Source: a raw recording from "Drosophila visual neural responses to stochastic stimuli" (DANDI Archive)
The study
The authors alter ion channel expression in single cell types of the motion-detection circuit in the optic lobe of living Drosophila, and ask how the timing of excitatory and inhibitory inputs relates to the speed tuning of the direction-selective T4 and T5 cells.

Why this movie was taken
It is one of many recordings, made to measure calcium signals of individual cell types during visual stimulation, in control and manipulated flies. This female fly overexpresses the potassium channel slowpoke in Tm3, an excitatory medulla input to T4. Tm3 neurons carry GCaMP6f (brighter when calcium rises), imaged by two-photon at 930 nm. One fluorescence panel; scale and orientation not recorded. The clip is an excerpt (raw frames 4707-5486 of 11577), with 4 raw frames averaged per movie frame, about 0.31 s apart, from 0 to 59.69 s. Times assume 13 Hz; the series header says 3 Hz, taken to be an error. What was shown to the fly, and when, is not stored. Horizontal stripes or uniform flicker are probably stray stimulus light. Frames appear already motion-corrected, so black margins or jumps may occur; contrast is fixed, smoothing is 1 px, and bleaching is uncorrected.

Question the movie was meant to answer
Does calcium in Tm3 neurons change during visual stimulation in a fly overexpressing slowpoke, and if so where and with what time course?

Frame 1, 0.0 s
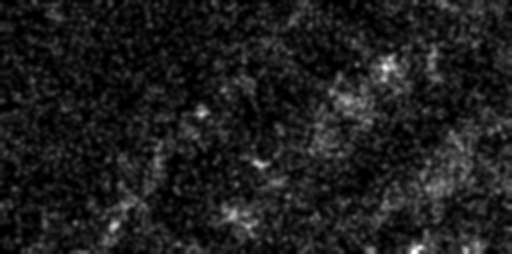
Tm3 neurons are columnar cells of the medulla, repeated across the visual map. From other work, they receive input from lamina neurons, chiefly L1, branch in several medulla layers and end in the lobula. They depolarise briefly when light increases, and their cholinergic output in medulla layer 10 excites T4 dendrites, where its timing relative to other inputs helps set direction and speed tuning. Slowpoke is a calcium-activated potassium channel: calcium entry and depolarisation open it, and potassium efflux pulls the membrane back down. Extra slowpoke should therefore shorten or shrink Tm3 responses, although faster repolarisation could also sharpen them. GCaMP6f reports calcium rather than voltage, and its own kinetics slow whatever is seen.

At the start, Tm3 calcium looks low to moderate and uneven. A row of fuzzy clumps, each probably the arbor of one or a few neighbouring columns, runs obliquely through the close-up, with one clump clearly brightest; a second, dimmer band lies roughly parallel, perhaps another arbor layer. Elsewhere there are only small bright spots and thin processes, and much of the field is near noise. One frame cannot separate resting calcium from differences in indicator expression or focal depth, so the brightest clump need not be the most active.

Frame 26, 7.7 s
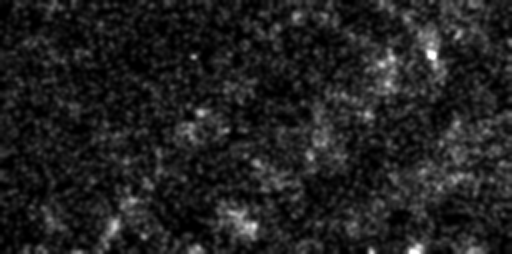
Tm3 calcium probably shifts locally rather than rising across the array, as would be expected if separate columns follow different points of the visual field. The clump that began brightest fades by about 2.5 s, when most arbors look dim, and partly recovers from 5.2 s. The small terminal or process beside it brightens modestly at 3.4 s and again at 5.5 s, then nearly doubles within 0.3 s to its strongest at 7.7 s. The clump beside it gains a little at the same time, so neighbouring arbors, or branches of one cell, may share the input. The broad parallel band also fades and then partly returns by 6.5 s.

A rise this quick would suit a Tm3 ON response to a light increment, and GCaMP6f could follow it. The same process drifting into focus is the main alternative, because spots at the field's edge brighten at 7.7 s too, and they come and go through the interval. Without stimulus times or a control fly, nothing here can be credited to slowpoke.

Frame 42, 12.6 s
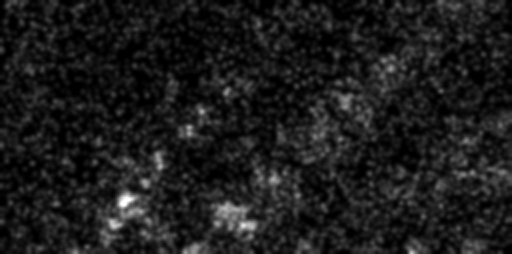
Tm3 calcium probably rises in short local pulses along the varicosity chain rather than across the array. The compact process that peaked at 7.7 s fades by 9.2 s and is nearly lost at 12.6 s. At the opposite end of the field, the lowest varicosity of the chain brightens modestly at 8.3 s and fades by 10 s. It brightens again at 11.4 s, reaches almost twice its usual signal at 11.7 s together with the neighbouring broad arbor, and has dimmed by 12.0 s. At 12.6 s the next varicosity along is brightest. The broad arbor dips between 11.7 and 12.6 s rather than staying bright.

The arbor and varicosities keep their places, so a sideways tissue shift alone fits poorly. A stimulus reaching adjacent columns in turn could do this, but one handover between two varicosities cannot establish a sweep. Focus drift remains possible, because spots at the nearby field edge dim as the chain brightens, and the broad arbor's dip could also be a change of depth. Rises this quick are compatible with brief Tm3 depolarisation despite extra slowpoke, but give no measure of the channel's effect.

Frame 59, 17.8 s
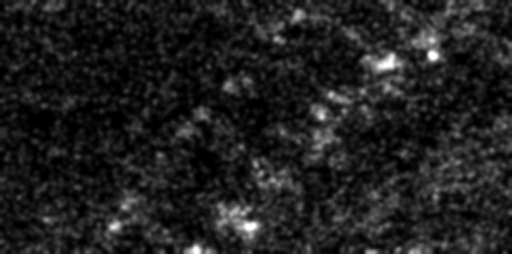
Tm3 calcium probably rises abruptly in several arbors at the end of this interval, after the earlier local activity has decayed. The lowest varicosity of the chain brightens again to a second peak at 13.2 s, as strong as the one at 11.7 s, and is back near its usual level by 14.2 s. The two lowest varicosities flare weakly together at 15.4 s. Return of the lowest varicosity after its neighbour had led weakens the idea of one orderly sweep along the chain, and suits repeated local pulses better.

The broad arbors in the neighbouring row stay diffuse and modest until 16.9 s, apart from a small rise near the far end at 14.5 to 15.1 s and a brief brightening midway along the row at 16.0 s. By 17.8 s the arbor at the far end of the row, a small spot beside it and part of the arbor at the opposite end are all bright, while the chain recovers only slightly. A shared light increment driving several columns could explain this, with rapid calcium entry despite extra slowpoke. However, the fuzzy far-end arbor also becomes compact as it brightens, so a focus shift onto terminals is a serious alternative, and whether the signal decays is not yet visible.

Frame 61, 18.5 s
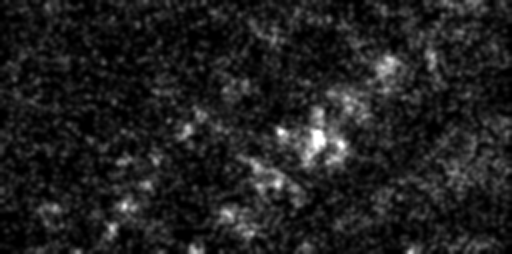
Tm3 calcium probably rises in the arbors midway along the row while the previous rise at both ends subsides or loses its form, so the columns are not following one shared time course. The central arbor is modest at 17.8 s, brighter at 18.2 s and strongest at 18.5 s, together with its flanking branches and a small spot nearby. The next arbor along the row gains a more modest signal and a thin oblique process. Meanwhile the compact spots beside the far-end arbor and in the opposite arbor dim by 18.2 s. The far-end arbor itself becomes more diffuse but keeps almost all its added signal at 18.2 s, and most of it at 18.5 s.

This weakens my suggestion of one light increment driving all these columns. Staggered local input, with rapid calcium entry and then clearance, could explain the exchange. However, the far-end arbor loses its compact shape with little loss of total signal, as a tilt or focus shift would produce, so its sharp look at 17.8 s was partly optical. The central rise is larger and stays in place. A rise over about 0.7 s fits Tm3 depolarisation through GCaMP6f, but still says nothing specific about slowpoke.

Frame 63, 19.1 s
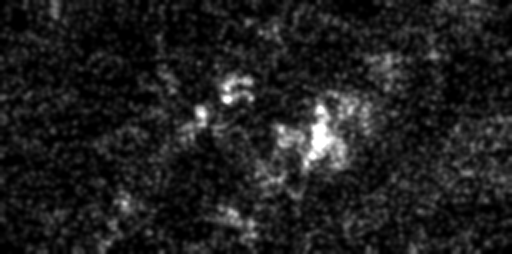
Calcium in the central Tm3 arbor probably keeps climbing while another, smaller arbor joins it. The central core stays bright at 18.8 s, then by 19.1 s the strong signal fills a continuous stretch of neurite with its flanking branches. To the side of the row, an arbor that was faint at 18.5 s gains a bright spot at 18.8 s and resolves into two curved, beaded branches at 19.1 s, as a nearby varicosity also brightens. The next arbor along the row loses its oblique process and dims, as does the far-end arbor.

The central rise has therefore lasted about 1.3 s since 17.8 s, longer than the 0.7 s I gave. Continued or repeated depolarisation could make calcium accumulate there, which would mean extra slowpoke does not abolish such signals. The core's near-fixed position supports this, but the suddenly sharp beaded branches could equally be neurites coming into focus.

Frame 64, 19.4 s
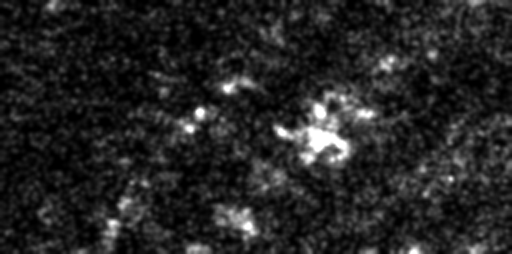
The central Tm3 arbor keeps high calcium for another 0.3 s, but the signal now occupies different branches. The core stays bright and nearly in place. A flanking branch that was diffuse at 19.1 s becomes a bright hook continuous with it, and the opposite side branch now ends in a compact bright varicosity. Meanwhile the stretch of neurite linking the core to the bead above it dims, leaving that bead isolated.

An arbor cannot regrow this fast, so either calcium has shifted among existing branches or the focal plane now cuts other neurites. I favour a substantial focus contribution: one of the two curved, beaded branches is lost, and fuzzy signal elsewhere condenses into compact spots at the same moment. The continuous stretch I described at 19.1 s may therefore have been partly an optical slice, not calcium filling one neurite. The persistent core still fits prolonged or repeated depolarisation, and no decay has begun there.

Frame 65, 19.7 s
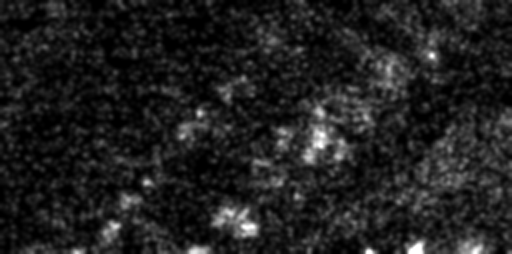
The central Tm3 arbor loses at least half of its added signal within about 0.3 s, probably because depolarisation has ended and calcium is being cleared. The core stays in place but is much dimmer, the hooked branch breaks into faint spots, and the varicosity on the opposite side branch dims by a similar fraction. The bead, the beaded branch and the paired varicosities beside the row dim too, so structures that brightened together now fall together.

Pumps and buffers would clear calcium, and extra slowpoke could hasten repolarisation. The speed alone cannot show that: in mouse dendrites GCaMP6f takes roughly 0.3 s to lose half its signal after a short spike train [PMC5138832], so a fall of about this size is what the indicator would give once calcium drops. Display saturation at 19.4 s hides how much more was lost.

The neighbouring lower arbor holds its brightness, spots at the nearby field edge brighten, and the far-end arbor spreads into a diffuse patch. A change of depth therefore accompanies the fall and may exaggerate it, but the collapse does not by itself argue against the prolonged depolarisation suggested by the preceding climb.

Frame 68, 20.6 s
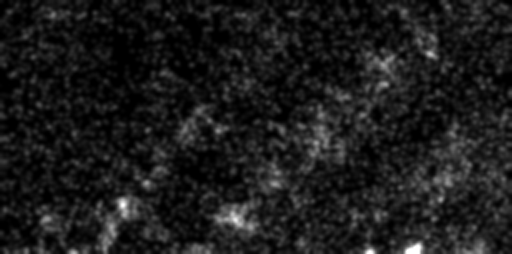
Calcium probably rises and begins to clear in a small Tm3 varicosity beside the row while the central arbor goes on decaying. The varicosity is modest at 19.7 s, more than twice as bright at 20.0 s, still bright but more compact at 20.3 s, and clearly dimmer at 20.6 s. The process next to it and a spot farther out brighten and fade with it, which suits branches of one cell or neighbours sharing an input.

Because the varicosity stays nearly in place, a brief depolarisation followed by calcium clearance fits, and GCaMP6f could follow it. Yet its hooked extension is lost after 20.0 s, and a faint linking neurite shows only at 20.0 and 20.3 s. The field-edge spots also stay bright throughout, so a depth shift that lasts about a second still contributes.

The central arbor falls in smaller and smaller steps, to roughly a fifth of its peak rise at 20.0 s and about a tenth by 20.6 s, and does not rebound. That graded tail is the form expected of calcium clearance, so its fall is probably real. The neighbouring lower arbor holds until 20.3 s, then dims as well. A single transient of this kind cannot show whether extra slowpoke hastened the decay.

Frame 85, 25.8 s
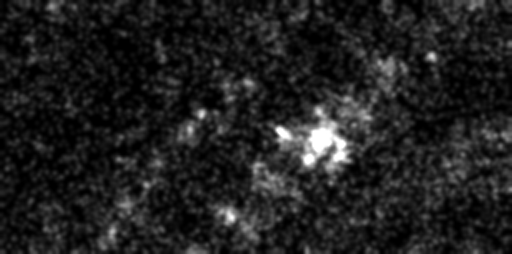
Calcium rises sharply in the central Tm3 arbor at the end of this interval, after about five quiet seconds. From 21.5 to 24.9 s the arbor is only a faint haze. It begins to climb at 25.2 s, is clearly brighter at 25.5 s, and by 25.8 s its core, flanking branches and a separate varicosity to one side are all bright. The neighbouring arbors along the row keep nearly the same diffuse look and place, so a focus shift explains this poorly, and the same core was active around 19 s. I therefore gave focus too much weight at 19.4 s, although it may still select which branches show.

Strong local input to one column, or a few overlapping cells, probably opened calcium channels there. Extra slowpoke evidently does not prevent a large rise, but the core saturates the display, so its size cannot be judged beyond an increase of at least threefold. A second flash of light at that point in the visual field is plausible; spontaneous activity is not excluded.

Separately, one varicosity in the chain flares from 23.1 s, peaks at 23.4 s and fades by 24.0 s. The far-end arbor and the terminal beside it brighten modestly together between 24.3 and 25.2 s, just before the central rise, and are not at their brightest when it arrives.

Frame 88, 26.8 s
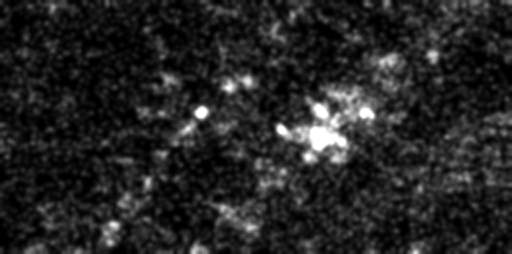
The central Tm3 arbor holds high calcium for at least another second, and the rise then reaches neighbouring neurites. The core stays bright and in place throughout, which suits sustained or repeated depolarisation better than the single brief flash I suggested at 25.8 s, although display saturation could hide a partial decay. Extra slowpoke has evidently not ended the signal quickly here.

The bead above the core, a spot in the next arbor along the row, the varicosity beside the row and the paired varicosities beyond it stay near their usual level until about 26.2 s, climb at 26.5 s and are bright at 26.8 s, roughly 0.9 s after the core. In the earlier episode they also came late, about half a second or more behind the core. The repeat favours a real sequence: input or calcium may build up more slowly in these neurites, or they may belong to partner cells recruited after the first. Focus is a weaker explanation, because the parallel band and field-edge spots change little between 26.5 and 26.8 s.

The separate side varicosity loses more than half of its rise at 26.2 s, then regains most of it by 26.8 s. GCaMP6f could just follow a brief pause in input, but a small depth change there and back is also possible.

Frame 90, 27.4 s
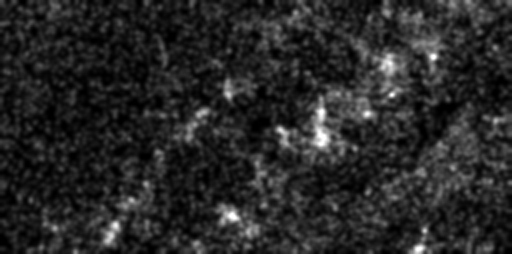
Calcium now falls in the central Tm3 arbor and nearby neurites, probably because depolarisation has ended and pumps are clearing calcium. At 27.1 s the flanking branches have weakened while the core is still saturated; by 27.4 s the core is clearly dimmer, though still above the haze seen before 25.2 s. Thin branches may clear calcium sooner through their high surface-to-volume ratio, but saturation could equally hide an earlier decline in the core. The spot in the next arbor, the varicosity beside the row and the paired varicosities beyond it dim over the same interval, so the decay is shared by the structures that rose together.

The far-end and lower arbors do not share the fall, and the far-end arbor and its terminal brighten slightly. Some change of depth is likely too: the parallel band gains a sharper edge and a narrow neurite now joins core and bead.

At half height the core's episode lasts about 1.6 s, somewhat longer than the 1.3 s of the one near 19 s. Both are long for a single brief ON response, which suits repeated input, but two episodes cannot establish stimulus locking or slowpoke's effect on decay.

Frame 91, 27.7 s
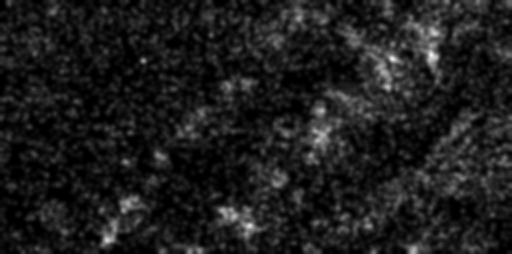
Calcium probably keeps clearing from the central Tm3 arbor, now about 0.6 s after its core was last saturated. The core dims from a compact bright mass to a diffuse star of short branches in nearly the same place, and the side varicosity almost disappears. Roughly a seventh of the peak rise is left. The fall is graded, as it was after 19.4 s, when the first step was steeper but a similar tail followed. Both suit calcium extrusion and GCaMP6f's own decay; how fast the membrane repolarised, and whether slowpoke helped, cannot be read from them.

Depth has probably shifted too. The neurite joining core and bead is gone, the spot in the next arbor is lost, and the arbor beyond it changes from a rounded clump to an oblique branch with a separate bright spot. The far-end arbor lengthens and brightens, and the lower arbor gains a second bright patch. Local calcium rises could contribute to these gains, but I would not call them responses, since neurites are exchanged across the row at the same moment.

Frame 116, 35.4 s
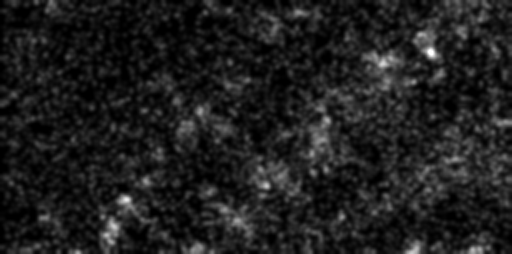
Calcium in the Tm3 row now returns to a low, uneven level, with no repeat of the strong central episode. The central arbor is a faint haze from 28.9 to 34.2 s, then brightens briefly at 34.5 and 34.8 s by about a fifth of the height of the strong episodes, and is nearly back to haze at 35.4 s. That small rise could be weak local input, but its branches stay diffuse and it barely stands above the arbor's usual fluctuation. The two strong episodes began about 7 s apart, so a strict repeat was due near 33 s and did not come, which weakens a regular 7 s drive as their cause.

The arbor near the far end of the row sinks almost to background at 30.2 s, while the field-edge spots and parallel band are at their brightest, so depth probably contributes to that loss. It regains signal from 32.3 s and is modestly bright at 35.1 s. The far-end terminal next to it brightens sharply at 35.1 and 35.4 s, probably a local calcium rise. However, the neighbouring arbor condenses and the lower arbor loses definition at 35.4 s, so focus may contribute. The varicosity chain also fluctuates, without a row-wide response or evidence specific to slowpoke.

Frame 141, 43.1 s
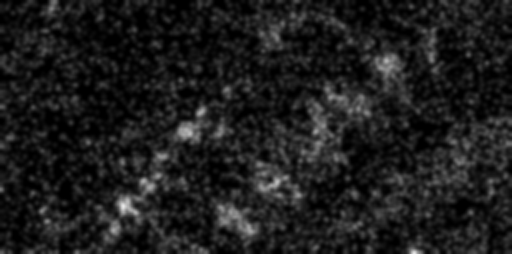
Calcium probably rises in turn along the varicosity chain at the end of this interval, the clearest chain event so far, while the row stays low. At 41.8 s the lowest varicosity is bright. At 42.2 s it has dimmed and one midway along the chain, with a short process beside it, is more than twice its usual brightness; it stays so until 42.8 s. From 42.5 s a varicosity between these two joins it, and by 43.1 s the one near the chain's far end has brightened too. The trend is away from the lower end, but one varicosity comes out of order. Local input passing between columns could do this. The field-edge spots and parallel band change little meanwhile, so focus explains the sequence less well than in earlier flares, although compact shapes still come and go.

Elsewhere, the bright spot in the far-end arbor has largely faded by 36.6 s, which fits the brief local rise I suggested. The arbor beside it brightens by 37.8 s, sinks nearly to background at 40.6 s and recovers by 41.5 s. Most of the row dims at 40.6 s while the parallel band remains visible, so shared loss of drive or a depth shift is likelier than a general loss of fluorescence.

The central arbor shows no strong episode. Nothing here isolates slowpoke's effect.

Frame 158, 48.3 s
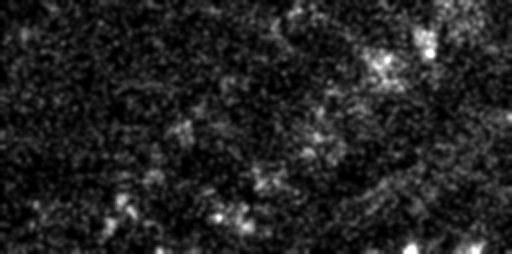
Calcium probably rises twice in this interval: briefly in the central Tm3 arbor, then more strongly in two adjacent arbors near the far end of the row. Most arbors are dim by 44.9 s. The central arbor brightens at 45.2 and 45.5 s, joined at 45.5 s by the bead above it, the side varicosity, the next arbor and, weakly, the paired varicosities beyond the row, and is back near its haze at 45.8 s. These are the same structures that rose in the two strong episodes, so this is probably a weaker activation of the same cell or column.

The far-end arbor has one compact spot at 44.0 s, fades to a diffuse patch at 44.9 s, and fluctuates at a modest level from 45.5 to 47.7 s. It then climbs over two frames to a broad, intense signal at 48.3 s, and the arbor beside it changes from diffuse haze to bright spots and branches. Shared local light input to neighbouring columns could depolarise both, with the rise not yet seen to decay.

Focus is a real alternative there: the lower arbor condenses into two spots, the field-edge spots brighten and the parallel band becomes finely fibrous at 48.3 s too.

The varicosity chain loses its earlier rise except at its lower end. Slowpoke's effect remains unreadable.

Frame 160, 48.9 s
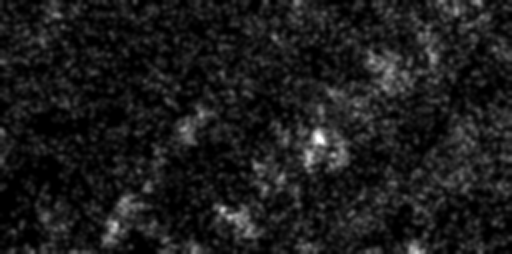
Calcium probably falls in the two Tm3 arbors near the far end of the row, while a local rise begins in an arbor midway along it. In the far-end arbor, the broad part dims by 48.6 s and a compact spot stays bright, then fades to a diffuse trace by 48.9 s. The arbor beside it weakens over both steps but keeps its place. Ending depolarisation followed by calcium clearance fits this graded fall, but the spot's steep last drop is near the limit of GCaMP6f decay. The field-edge spots fade and the parallel band loses its fibres too, so the sharp 48.3 s peak was probably partly a focus gain on top of the slower rise.

The midway arbor, probably the central one, is hazy at 48.6 s and has a bright core with two flanking patches at 48.9 s. Fresh local input could open calcium channels there while the other columns decay, but one frame cannot exclude refocusing or show how extra slowpoke shapes it.

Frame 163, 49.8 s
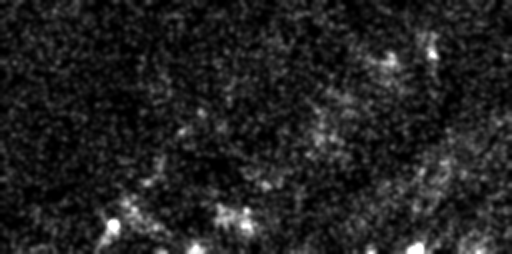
Calcium in the central Tm3 arbor probably completes a short rise and fall, supporting the local response I suspected at 48.9 s. The core spreads into a bright elongated mass at 49.2 s, with signal in the bead above it and, more weakly, in the arbors on either side and the paired varicosities beyond the row. At 49.5 s the core breaks into smaller spots while the bead is at its brightest, so the bead again trails the core. By 49.8 s only haze remains. At half height this episode lasts about 0.7 s, roughly half as long as the two earlier ones, which suits a briefer or weaker input; it need not mean that extra slowpoke repolarised the cell faster. The core's fall is graded over three frames, as calcium clearance would be.

Depth may sharpen the last step. A varicosity at the lower end of the chain goes from modest to saturated between 49.5 and 49.8 s and shows a thin process, as field-edge spots brighten and the far-end and lower arbors condense. A local calcium rise there is possible, but a depth shift across the tissue probably contributes to these gains.

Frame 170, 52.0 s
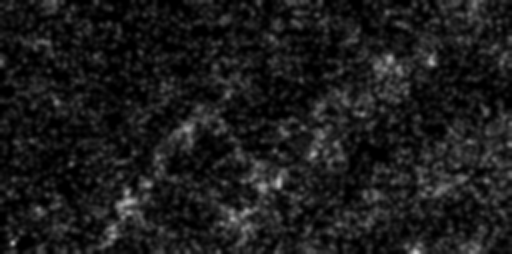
Tm3 calcium probably drains back toward its low, uneven level after the local activity near 49 s. The varicosity at the lower end of the chain, saturated at 49.8 s, loses brightness over the next two frames while becoming elongated. This graded fall suits calcium clearance after brief depolarisation. The varicosity is compact and bright again at 51.1 s, then dim by 51.4 s. Several other beads along the chain sharpen at 51.1 s too, so the rebound could be weak renewed input or a better focal plane.

By 52.0 s the lower and far-end arbors have faded and the central arbor has not recovered. The field-edge spots have dimmed as well, so some of the loss is probably a depth shift.

The upper chain now appears as a faint, nearly continuous strand rather than separate beads. Its varicosities may therefore belong to neurites packed in one layer, with focus partly deciding which stand out. Slowpoke's contribution to the decay remains unreadable.

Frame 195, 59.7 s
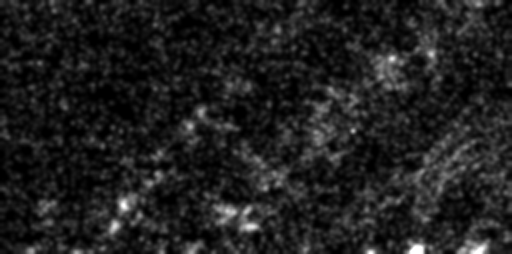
Tm3 calcium stays low and uneven, with brief local rises and no strong central episode. At the lower end of the varicosity chain, one elongated varicosity brightens at 54.5 s, peaks at 54.8 s and is back to haze by 56.0 s. Brief depolarisation with calcium clearance fits, and this spot has flared before. Around 56.6 to 56.9 s the far-end and lower arbors and the next varicosity of the chain brighten modestly together, with only a slight gain in the central arbor. Shared weak input could do this, as could a change of depth.

By 59.7 s the parallel band is finely fibrous, the field-edge spots are bright and the lower arbor shows two compact spots, as at 48.3 s, so that combination probably marks a particular focal depth. No row arbor now approaches the intensity the far-end arbor had then, so I gave focus too much weight there; much of that rise was probably calcium.

Over the clip, Tm3 calcium appears to change locally, for under a second to nearly two seconds, despite extra slowpoke. The central arbor and its companions form one group that rises together, with the companions lagging, while the chain and far-end arbors follow other time courses. Tying this to stimulus or channel needs stimulus times and control flies.

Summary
Tm3 neurons carry light-increment signals through the medulla and excite T4. Depolarisation lets calcium in, GCaMP6f brightens, and pumps then clear the calcium; slowpoke should speed repolarisation. Here Tm3 calcium stays low and uneven most of the time, with local, staggered rises. The lower varicosities of the chain pulse between 11.4 and 13.5 s. The central arbor climbs from about 18.2 s, is strongest at 19.4 s and decays over the next second. It rises again from 25.2 s, is high from 25.8 to 27.1 s and decays by about 28 s. It has a weak rise at 45.2–45.5 s and a shorter episode at 48.9–49.5 s. The bead above it, the next arbor and varicosities beside the row rise in the strong episodes too, about half a second to a second after the core. Chain varicosities brighten in turn at 41.8–43.4 s, and the far-end arbor and its neighbour peak at 48.3 s. By 59.7 s activity is low. Depth shifts contribute to many small changes, but the central episodes do not track the structures that best report depth.

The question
Partly. Tm3 calcium very probably changes despite extra slowpoke, most clearly in the central arbor, which brightens at least threefold twice. At half height its episodes last about 1.3, 1.6 and 0.7 s. Rises take about 0.3 to 1 s, and roughly a tenth of the signal is left about 0.9 s after the last peak frame. Saturation and GCaMP6f kinetics hide true amplitude and speed.

No strong array-wide rise appears. In contrast, recordings from a control fly, another slowpoke fly and a slowpoke-RNAi fly show many Tm3 arbors rising together in blocks of about 5 s every 10 s, as a repeated visual stimulus would cause; a second slowpoke fly is weak like this one. If this fly saw the same timing as the other recordings of equal length, blocks fell near 5–10, 15–20, 25–30, 35–40, 45–50 and 55–60 s. The strong central episodes lie within them, and the central signal averages about a third higher in blocks than between; the chain does not follow them. This suggests, but does not prove, visual drive. One strong slowpoke fly and one control, each at its own depth and brightness, cannot show that slowpoke caused the weak response here.

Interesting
1. The central core leads, and its bead, the next arbor, the varicosity beside the row and the paired varicosities beyond it follow about 0.5–1 s later, in both strong episodes. They lie roughly in line across the row, so they may be different-layer branches of one Tm3 cell or of cells in one column; Tm3 cells spread over more than one column [PMC5435463]. Fairly sure they co-vary in this order, unsure they share a cell. Test: single-cell labelling, with faster imaging of all layers.

2. Chain varicosities brighten in turn away from the chain's lower end at 41.8–43.4 s, with one out of order, and others flare alone (23.4, 54.8 s), mostly between the inferred stimulus blocks. This could be a moving local input, decrement-driven or spontaneous activity, or other cells; depth may still contribute. Low to moderate confidence. Test: add a calcium-insensitive red marker and known stimulus times.

3. The central arbor responds strongly in two successive inferred blocks, barely in the next, then weakly and briefly. Adaptation, a changing stimulus sequence or chance could explain this. Moderately sure of the pattern, unsure of its cause. Test: repeat identical stimuli and darkness in control and slowpoke flies, with voltage imaging.

